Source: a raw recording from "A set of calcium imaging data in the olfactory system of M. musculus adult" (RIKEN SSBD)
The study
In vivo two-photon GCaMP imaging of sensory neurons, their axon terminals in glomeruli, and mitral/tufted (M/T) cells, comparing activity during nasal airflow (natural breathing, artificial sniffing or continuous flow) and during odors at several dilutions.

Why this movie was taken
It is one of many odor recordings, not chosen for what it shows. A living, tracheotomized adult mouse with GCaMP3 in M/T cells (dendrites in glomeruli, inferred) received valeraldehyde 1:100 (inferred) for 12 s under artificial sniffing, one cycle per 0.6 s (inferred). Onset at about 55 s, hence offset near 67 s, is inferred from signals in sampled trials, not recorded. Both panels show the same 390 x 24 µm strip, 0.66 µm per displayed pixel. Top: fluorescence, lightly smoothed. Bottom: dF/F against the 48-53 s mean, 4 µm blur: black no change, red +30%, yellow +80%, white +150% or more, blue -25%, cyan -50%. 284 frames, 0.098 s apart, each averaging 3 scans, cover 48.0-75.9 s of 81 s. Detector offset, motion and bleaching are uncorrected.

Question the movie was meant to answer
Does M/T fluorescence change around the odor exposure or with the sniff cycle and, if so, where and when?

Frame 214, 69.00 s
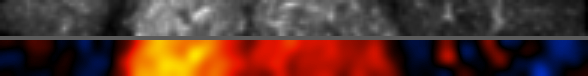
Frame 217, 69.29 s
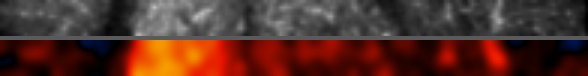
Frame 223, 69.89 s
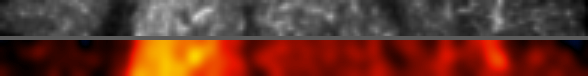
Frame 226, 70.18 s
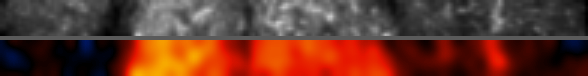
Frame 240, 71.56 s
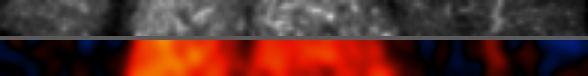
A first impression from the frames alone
Airflow-timed rhythm in the centre is amplified after odor, although the centre adapted most during odor. Seen: before odor, central crests stay below 9%; afterwards they grow over four sniffs from about 23% to 35% and still reach about 29% at 75.6 s, with troughs raised to about 9-16%. During odor the same territory fell from about 90% to crests near 40%. The right flank's rhythm hardly changes. Inference: recovery from adaptation combined with persistent extra drive, potentiated sensory release, reduced inhibition, or residual odor at a sensitive receptor. A glomerulus-specific aftereffect on airflow coding would matter for how a sniff after an odor is read.

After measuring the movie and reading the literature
Airflow rhythm stays enlarged after an odor ends
In four of four recordings of one mouse bulb field, after 12 seconds of odor the output-cell dendrites of the central patch follow each puff of air about two to eight times more strongly than before, while the patch on its right barely changes; why is untested.

What cannot be decided comes first: no odor trace, airflow trace, odor-free trial or other odor was available, so the cause of the effect is untested. The effect itself is solid within one field.

Mitral and tufted cells, the bulb's output neurons, can follow each puff of air without odor. In the central territory this rhythm is small before valeraldehyde and larger after it. The first reader's values hold: crests up to 8% before, 23% rising to 37% after, 29% at the end. The gain is present in 4 of 4 recordings (7.6, 2.4, 1.9 and 2.3-fold) and in all 20 column bins of the centre each time. Pre and post cycles do not overlap. The right territory gains 0.97 to 1.19-fold. These are repeat trials of one field, not independent animals.

Phase adds the most. Relative to the right, the centre sits near -168 degrees before odor, near +60 during it, and between -158 and -170 after, consistently across 20, 32 and 20 windows. In the centre, the enlarged rhythm is at the pre-odor airflow phase rather than the strong-odor phase.

Several results cut against a simple story. The effect is not confined to the centre: the neighbouring territory M also gains a small rhythm in 4 of 4, at its odor-like phase. Left changes inconsistently. 'Adapted most' holds in 3 of 4 files and fails in _2, where the gain is greatest. Amplitude and mean fall near one line (r=0.99), suggesting one sniff-locked signal smeared by GCaMP3, but within trials the correlation is only 0.42 to 0.53 and odor windows fall below the line.

The lowest-numbered file has the smallest pre-odor rhythm. Carry-over between trials would explain that, but it is one transition with assumed order and no further rise.

Residual odor at a sensitive receptor (about 50% as contributor), reduced inhibition and lasting excitability remain open. Recovery alone is unlikely, because the response overshoots. Motion and display are rejected; averaging three scans cannot create a gain, and the excerpt hides only how long it lasts.

Of papers opened, PMC3610170 is nearest: summed sniff transients, with offset responses attributed to sniff bursts. What is left as new is a territory-limited gain at airflow phase under artificial sniffing. The 'odor afterimage' paper and the probable source paper could not be read and may already contain it. This is a good observation and a modest discovery.

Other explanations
Causes may overlap, so probabilities do not sum to 1.

(a) Residual valeraldehyde acting on sensitive receptors. About 50% as a contributor.
For: slow decline; M stays bright and keeps an odor-like phase after offset.
Against, weakly: centre post phase is 130-154 deg from its odor phase. A trace dose need not share the strong-dose phase. Needed: odor trace or washout change. Cannot be run.

(b) Recovery from adaptation alone. About 10%.
Against: response overshoots the pre-odor level in 4 of 4, most in the file without excess adaptation. It may explain regrowth over 3-5 sniffs.

(c) Reduced lateral inhibition. About 25% as a contributor.
For: M rises and centre regrows as left and right fall. Against: >8 s is long for rebound (inference). Needed: inhibitory-cell imaging or block. Cannot be run.

(d) GCaMP3 nonlinearity on a raised mean with unchanged input. About 20% as main cause.
For: AC follows DC. Against: M has post DC 0.48-0.51 but AC only 0.013-0.019; this compares different cells, so it is not decisive.

(e) Changed airflow or pressure at valve closing. About 10%.
Against: right gain only 0.97-1.19. A territory-specific effect is not excluded; PMC6768483 reports pressure-driven responses in the lateral bulb. Needed: flow trace.

(f) Motion, focus, bleaching, display. <3%: grey and colour agree, shifts <=1.3 display px, all 20 centre bins gain, 4 of 4.

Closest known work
Nearest paper opened: PMC3610170 (passages). Same: M/T glomerular calcium built from summed sniff transients. Differs: awake-mouse offset responses attributed to sniff bursts, while here sniffing is artificial and the right territory does not gain. What is left as new relative to it: a territory-limited gain of the airflow-phase rhythm after odor.

Nearest lead, NOT opened: Patterson et al. 2013 PNAS (PMC3761593, closed); title says bulb odor representations 'persist as an odor afterimage' (seen in reference lists). It may already contain the kind of effect.

Iwata et al. 2017, NOT opened: per PMC13116878 (passages), airflow-responsive mitral dendrites occupy 80% of glomeruli. Same preparation; may contain this.

PMC3578271 (passages): transient OFF responses in juxtaglomerular cells; different cells, no rhythm.
PMC6768483 (passages): post-odor activation in ventral lateral bulb and pressure responses; rival mechanism.
PMC5960692 (passages): post-stimulus responses in flies; no sniff rhythm.
PMC4672005 (passages): M/T timing shifts with concentration and adaptation; post-odor gain not in passages read.
PMC7378796 (passages): sniff-locking in sensory, mitral and tufted signals; post-odor gain not in passages read.

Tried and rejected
Frame repeats and saturation and colour-scale artefact: rejected. Drift: at most 1.3 display px in the centre, rejected as cause of a gain in all 20 bins.

Processing of the raw data: each frame averages 3 scans (0.098 s), about 6 samples per 0.6 s cycle. Averaging attenuates the rhythm slightly and equally before and after, and cannot create a gain. Blur and territory averaging can mix neighbours, but the right does not gain and amplitude dips at territory borders. dF/F uses 48-53 s as baseline; the gain is the same in grey units, a ratio unaffected by the baseline or the offset. The excerpt (48.0-75.9 s) hides the decay and the earlier baseline, so duration and carry-over are not testable.

Column map as a discriminator: failed. Absolute phase across the file: limited by frequency error, so phase relative to right was used; right's own phase may move about 30 deg in odor, too little for the centre's flip. Excess adaptation as precondition: fails in _2.

